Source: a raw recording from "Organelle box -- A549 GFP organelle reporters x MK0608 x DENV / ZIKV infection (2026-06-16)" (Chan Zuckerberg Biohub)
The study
Live A549 human lung adenocarcinoma cells, each well with one GFP organelle marker and one mCherry virus reporter, are imaged with or without dengue or Zika virus, and with MK-0608 (an inhibitor of viral genome replication) or DMSO vehicle.

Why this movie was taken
It is one of 16 fields of Zika-infected wells given 30 µM MK-0608, in a collection comparing drug and infection arms; fields of one well may overlap and are not independent replicates. Top left: GFP-TOMM20, mitochondrial outer membrane. Top right: label-free phase, one plane. Bottom left: mCherry pAL17, a ZIKV translocation sensor; from general knowledge, such sensors are anchored in the endoplasmic reticulum and move to the nucleus once the viral protease cuts them. Bottom right: merge, GFP green, mCherry magenta. Spinning-disk confocal, 0.353 µm per pixel. Four frames, at 0, 6, 12 and 18 h after the first; filming began a few hours after virus was added, dose not given. GFP is a maximum projection that may not span the whole cell depth; fluorescence is shown with gamma 0.7 and may saturate. No bleaching, drift or focus correction. Cells can move, divide or detach unseen between frames.

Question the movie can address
In Zika-exposed cells given MK-0608, do the sensor's location and the mitochondria's form and arrangement change over 18 h, and in which cells?

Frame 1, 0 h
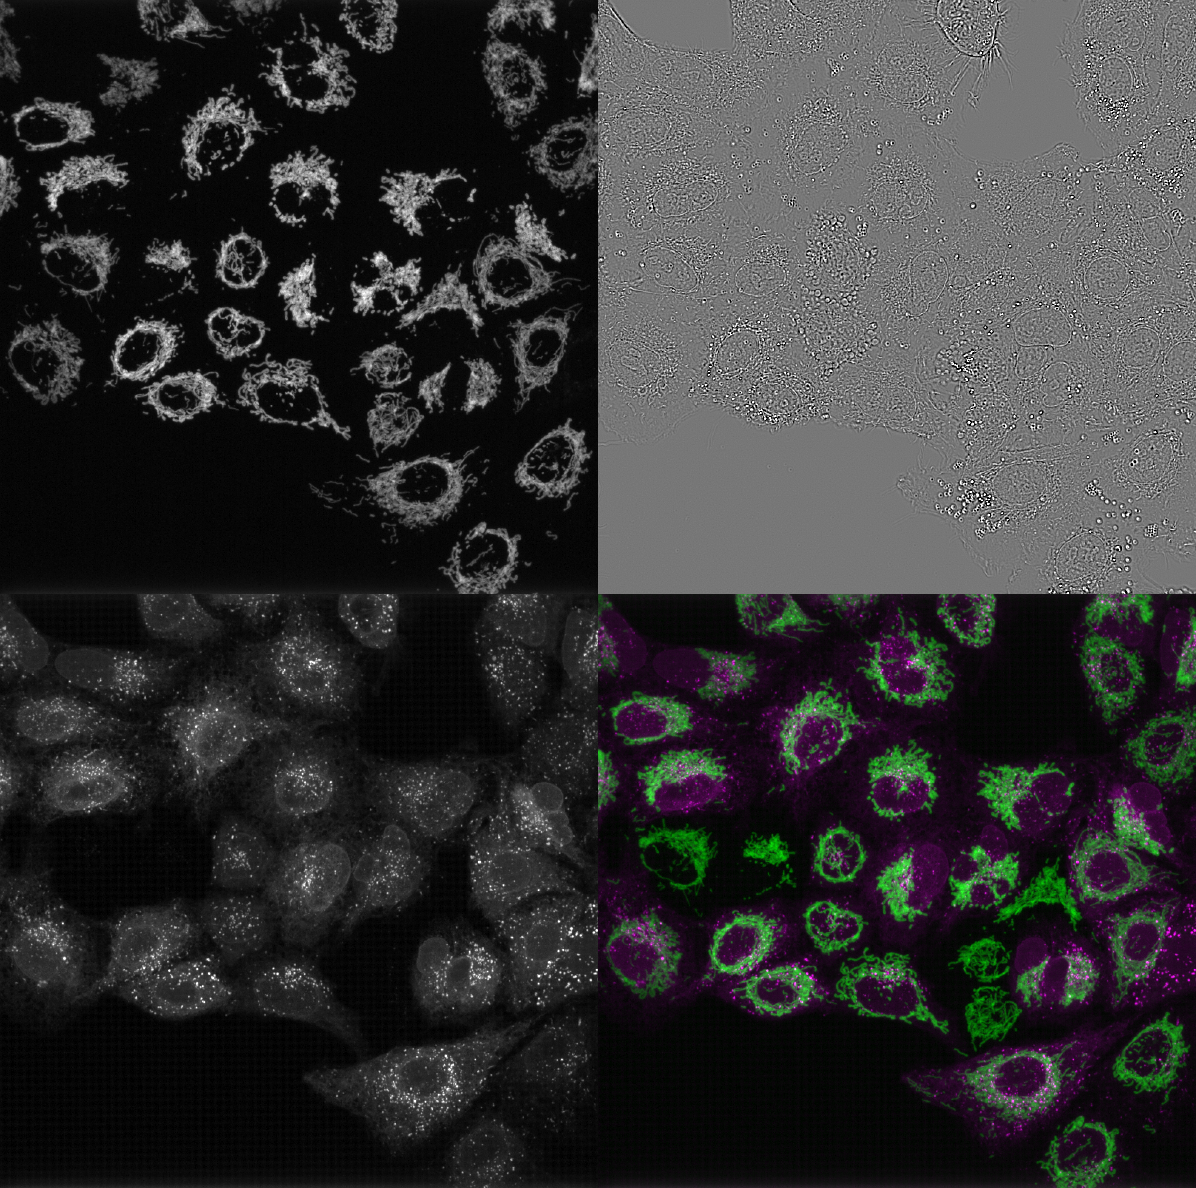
These A549 cells, an epithelial line from lung, form a patchy sheet with a free edge. GFP-TOMM20 marks the outer membrane of their mitochondria, whose shape reflects the balance of fission, fusion and transport along microtubules. In known Zika biology, the incoming RNA is translated at the ER, NS2B-NS3 protease cuts the polyprotein, and NS5 polymerase copies the genome. MK-0608, a nucleoside analogue, should stop that copying but not translation of the incoming genomes, so a little protease could still be made. The movie asks whether protease activity ever builds up enough to send the sensor into nuclei, and whether mitochondria change with it.

At this baseline, most cells keep dense, tubular mitochondria wrapped around the nucleus, while several gather them into a cap on one side; no widespread fragmentation is evident. The sensor lies in a fine cytoplasmic mesh and a thin rim around many nuclei, as expected while it is still tethered to the ER; a similar published Zika reporter sits there until cut (PMC5850402). It also fills perinuclear puncta, possibly lysosomes, where mCherry resists degradation. Several nuclei carry smooth signal, some as bright as their cytoplasm, and a few are lobed. Uninfected wells of this experiment show both, so neither identifies infection; the nuclear signal is probably reporter background. A few cells with clear mitochondria have almost no sensor and cannot report protease activity. In phase, one cell at the sheet's upper border is rounded, with retraction fibres.

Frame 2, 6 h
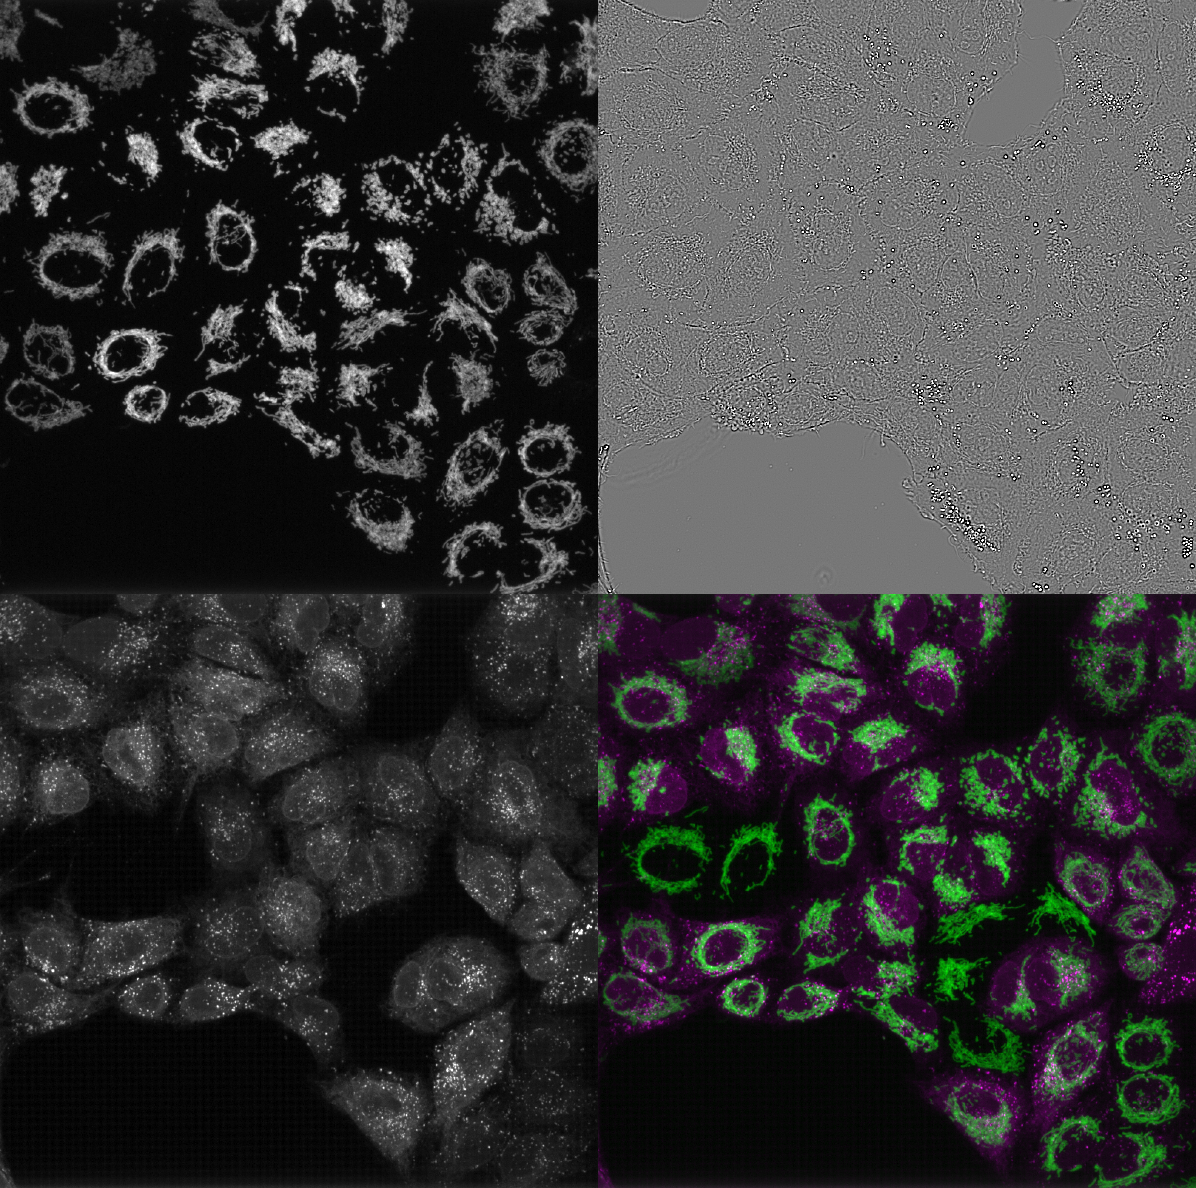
The sheet keeps growing and filling its gaps, with no population-wide sign of rising protease activity. More cells occupy the field, and many are smaller and more tightly packed. The upper gap has narrowed to a cleft, about half its former area, and the rounded cell there is gone. It may have divided and respread, but a six-hour step hides that. Pairs of similar neighbours, including sensor-poor ones, suggest division, though migration could also bring cells in.

The sensor remains mostly cytoplasmic and punctate, and many nuclei still show the thin rim of tethered sensor. Several carry smooth signal, but it does not clearly exceed their cytoplasm across the sheet. This quiet cannot be credited to MK-0608: Zika-infected fields given only vehicle also show few filled nuclei by this time, so an early stage of infection would look the same, as would a low infected fraction.

Mitochondria stay tubular in most cells, yet a few neighbours below the cleft now hold short, separated pieces. Their sensor shows no distinct nuclear shift, so this local fragmentation could reflect recent division, stress or spreading. Uninfected wells also contain cells with short, granular mitochondria, so it cannot be assigned to Zika.

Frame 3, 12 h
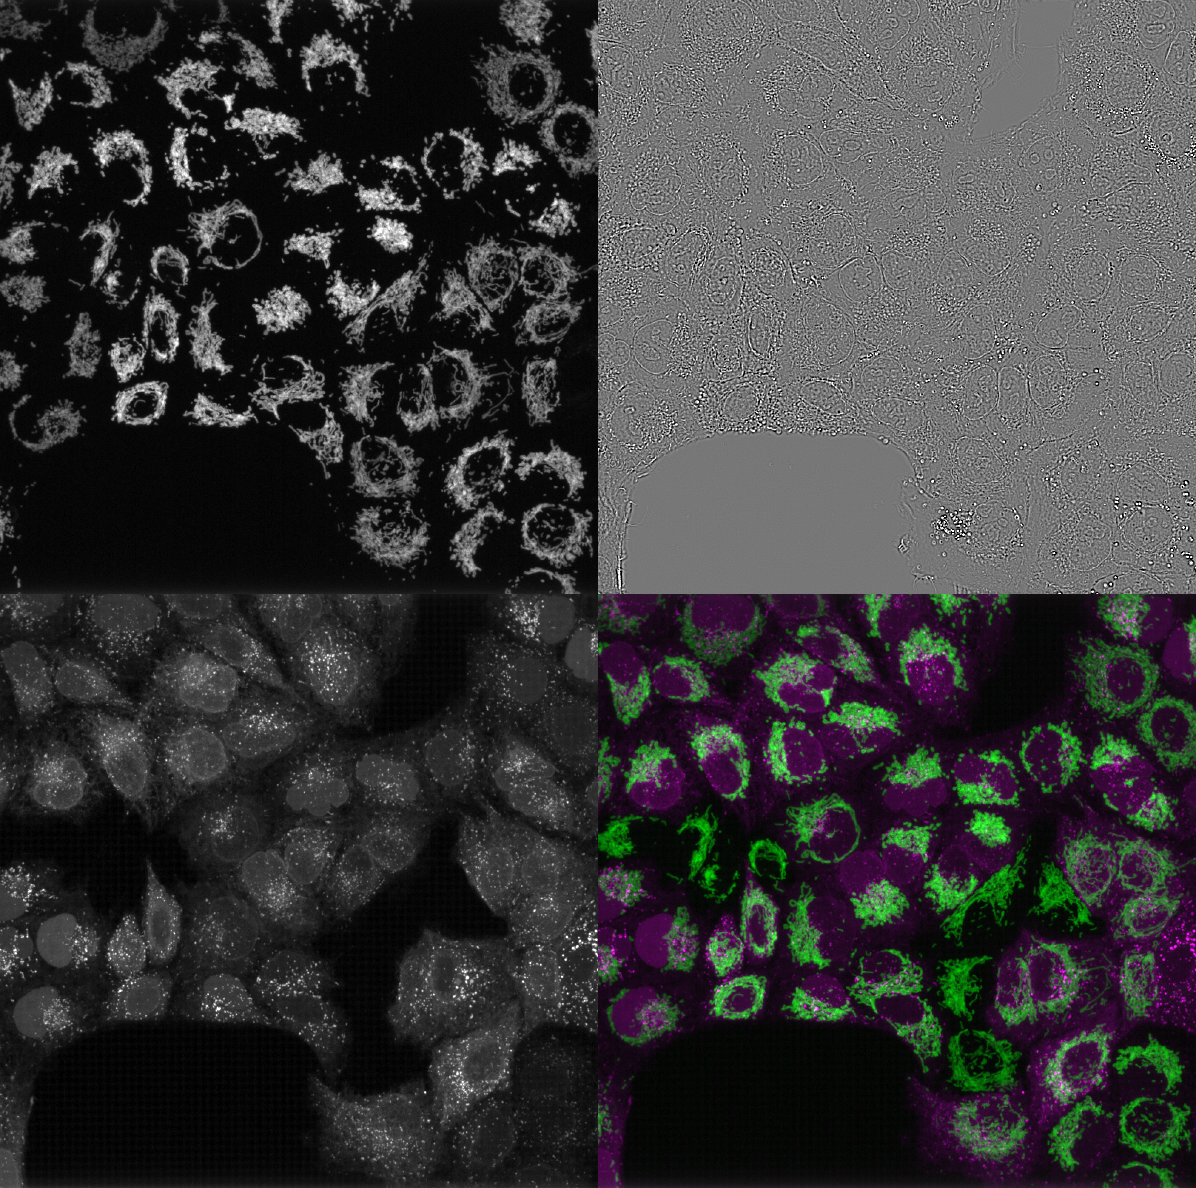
A minority of cells now hold more sensor in the nucleus than in the surrounding cytoplasm, the first sign in this field that could mean protease activity. The clearest are beside the gap, toward its left flank, where two nuclei are smoothly filled to roughly four times their surroundings; several in mid-sheet are subtler. Sampled uninfected nuclei rarely pass twofold, so reporter background is an unlikely reason for the two bright cells, though it could explain the subtler ones. Translation of incoming genomes, or replication escaping MK-0608, could supply the protease. Vehicle-treated infected fields already have far more filled nuclei at this time, so the drug has probably slowed the build-up here, with the caution that each treatment is one well.

Many of these cells gather their mitochondria into a cap beside the nucleus, and in mid-sheet the caps look dense and granular, while sensor-poor neighbours keep long tubules. In known Zika infections, ER remodelling can displace and fragment mitochondria, but caps existed at baseline, and similar dense, granular caps occur in uninfected wells. Below the cleft, short pieces persist, which weakens the idea of brief fission at division, although cell identities are uncertain.

The sheet stays intact and crowded, and cells now line the gap's left flank, with no widespread death.

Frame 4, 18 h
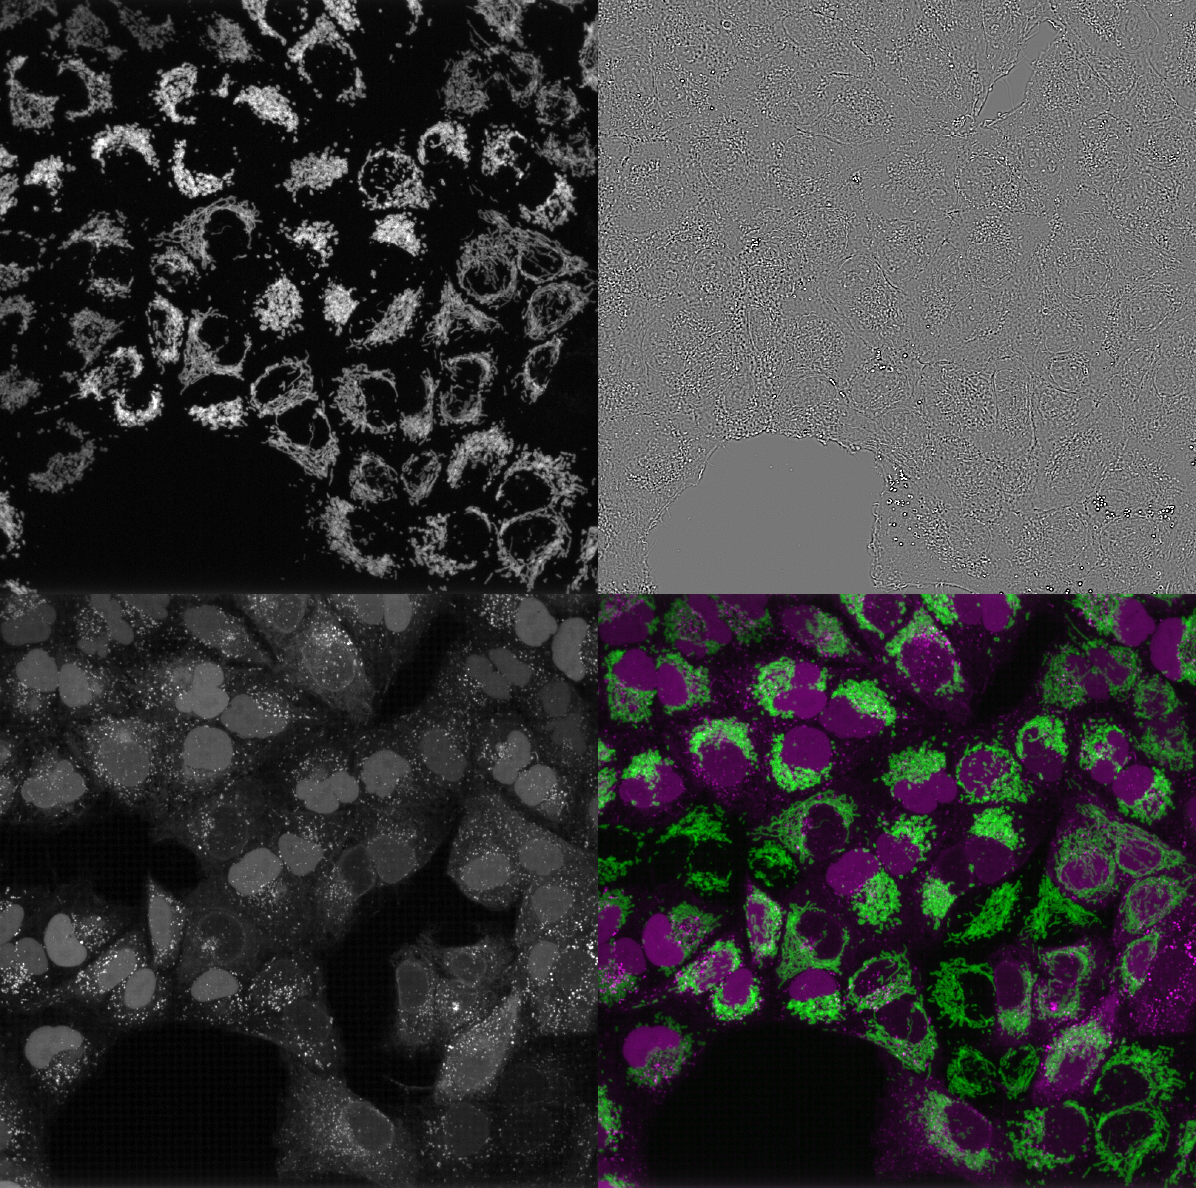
Viral protease activity has probably become common in this part of the sheet despite MK-0608: the sensor now fills many nuclei across the upper, middle and left regions more brightly than the surrounding cytoplasm. Clearly filled nuclei roughly double since 12 h, to about 26, typically at three times their surroundings. Another field of this well does the same, while uninfected wells, with or without drug, show no such rise, so reporter leakiness is a poor explanation. Vehicle-treated infected fields reached this state about six hours earlier and now have brighter nuclei. MK-0608 therefore probably delays and weakens the response without preventing it, though one well per arm cannot settle this. Replication may have escaped the drug, or begun before it acted.

The mitochondrial response is less clear. Above the lower gap, what appear to be two tracked cells trade tubules for short, granular pieces cupped beside sensor-filled nuclei, while some close neighbours without translocation keep long tubules. Yet several cells toward the right also keep long tubules although their nuclei now hold about twice as much sensor as their surroundings, up from near equality. Across the field, mitochondrial length hardly changes and matches uninfected wells, which also contain granular caps, whereas vehicle-treated infected cells do fragment. Fragmentation is thus not a general partner of translocation here; it may come later.

Some nuclei were lobed from the start, but the two that filled first beside the gap change from ovals to kidney shapes, hollowed toward their sensor puncta. Expanding ER may press on them.

Both gaps narrow and the sheet persists, so the cells change without widespread death.

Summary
Zika RNA is translated at the ER, where the viral protease cuts viral polyprotein and should also release the sensor to enter nuclei. MK-0608 should block genome copying, leaving only translation of incoming RNA; in Vero cells 11 µM almost abolished viral antigen (PMC4862633).

At 0 h the A549 sheet had mostly tubular, perinuclear mitochondria, some already capped to one side, and sensor in an ER-like mesh, nuclear rims and puncta, with modest background signal in several nuclei. By 6 h the cells were more numerous and crowded. A few held short mitochondrial pieces, but the sensor had not clearly shifted. At 12 h a minority of nuclei outshone their cytoplasm, most clearly beside the lower gap. By 18 h many nuclei in the upper, middle and left regions were filled with sensor, often beside dense, granular mitochondria, while several cells toward the right kept long tubules although their nuclei had gained sensor more modestly. The lower gap halved in area over 18 h without widespread death. Probably, protease built up in many cells despite the drug, because replication escaped it or started before it acted, but about six hours later than in vehicle-treated infected wells.

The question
Partly answered. The sensor's location does change: it is mainly cytoplasmic at 0 and 6 h, nuclear in a minority at 12 h and in many cells at 18 h, unevenly across the sheet. A second field of the well agrees, and uninfected wells show no such rise, so infection is the likely cause. Vehicle-treated infected fields fill as many nuclei by 12 h and more brightly by 18 h, which fits delay and partial inhibition. Mitochondria are less decisive. Two apparently tracked cells turn granular as their nuclei fill, but across the field mitochondrial length barely changes and equals that in uninfected wells, sensor-filled and unfilled cells do not differ clearly at 18 h, and granular caps occur without virus. Clear fragmentation appears in the vehicle-treated infected wells. Six-hour gaps limit tracking and the order of events, and one well per arm cannot measure the drug's effect.

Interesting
1. Two of the first sensor-filled nuclei turn from ovals at 12 h to kidney shapes at 18 h, hollowed toward their sensor puncta, and deep indentations are common in vehicle-treated infected wells. Zika replication vesicles are known to cluster on one side of the nucleus in A549 cells (PMC13288479) and may press on it. Lobing alone is not a sign of virus, since lobed nuclei occur at 0 h and in uninfected wells. Moderate confidence in the shape, low in the cause. Test with z-stacks of a DNA dye and SEC61B, plus staining for double-stranded RNA.

2. Sensor-filled nuclei cluster, and adjacent ones often look alike. Daughters may inherit infection, or virus may spread locally; uneven initial exposure could also do this. Low to moderate confidence. Test with 15-minute imaging for lineages, and neutralising antibody added after entry to block released virus.

3. One sensor-poor cell in mid-sheet seems to turn from long tubules at 12 h to shorter, denser mitochondria at 18 h. It could be infected but unreported, stressed by its neighbours, or simply varying as uninfected cells do. Low confidence, because its identity is uncertain. Test by fixing at 18 h and staining viral NS3 or envelope protein, then scoring mitochondria by infection status.

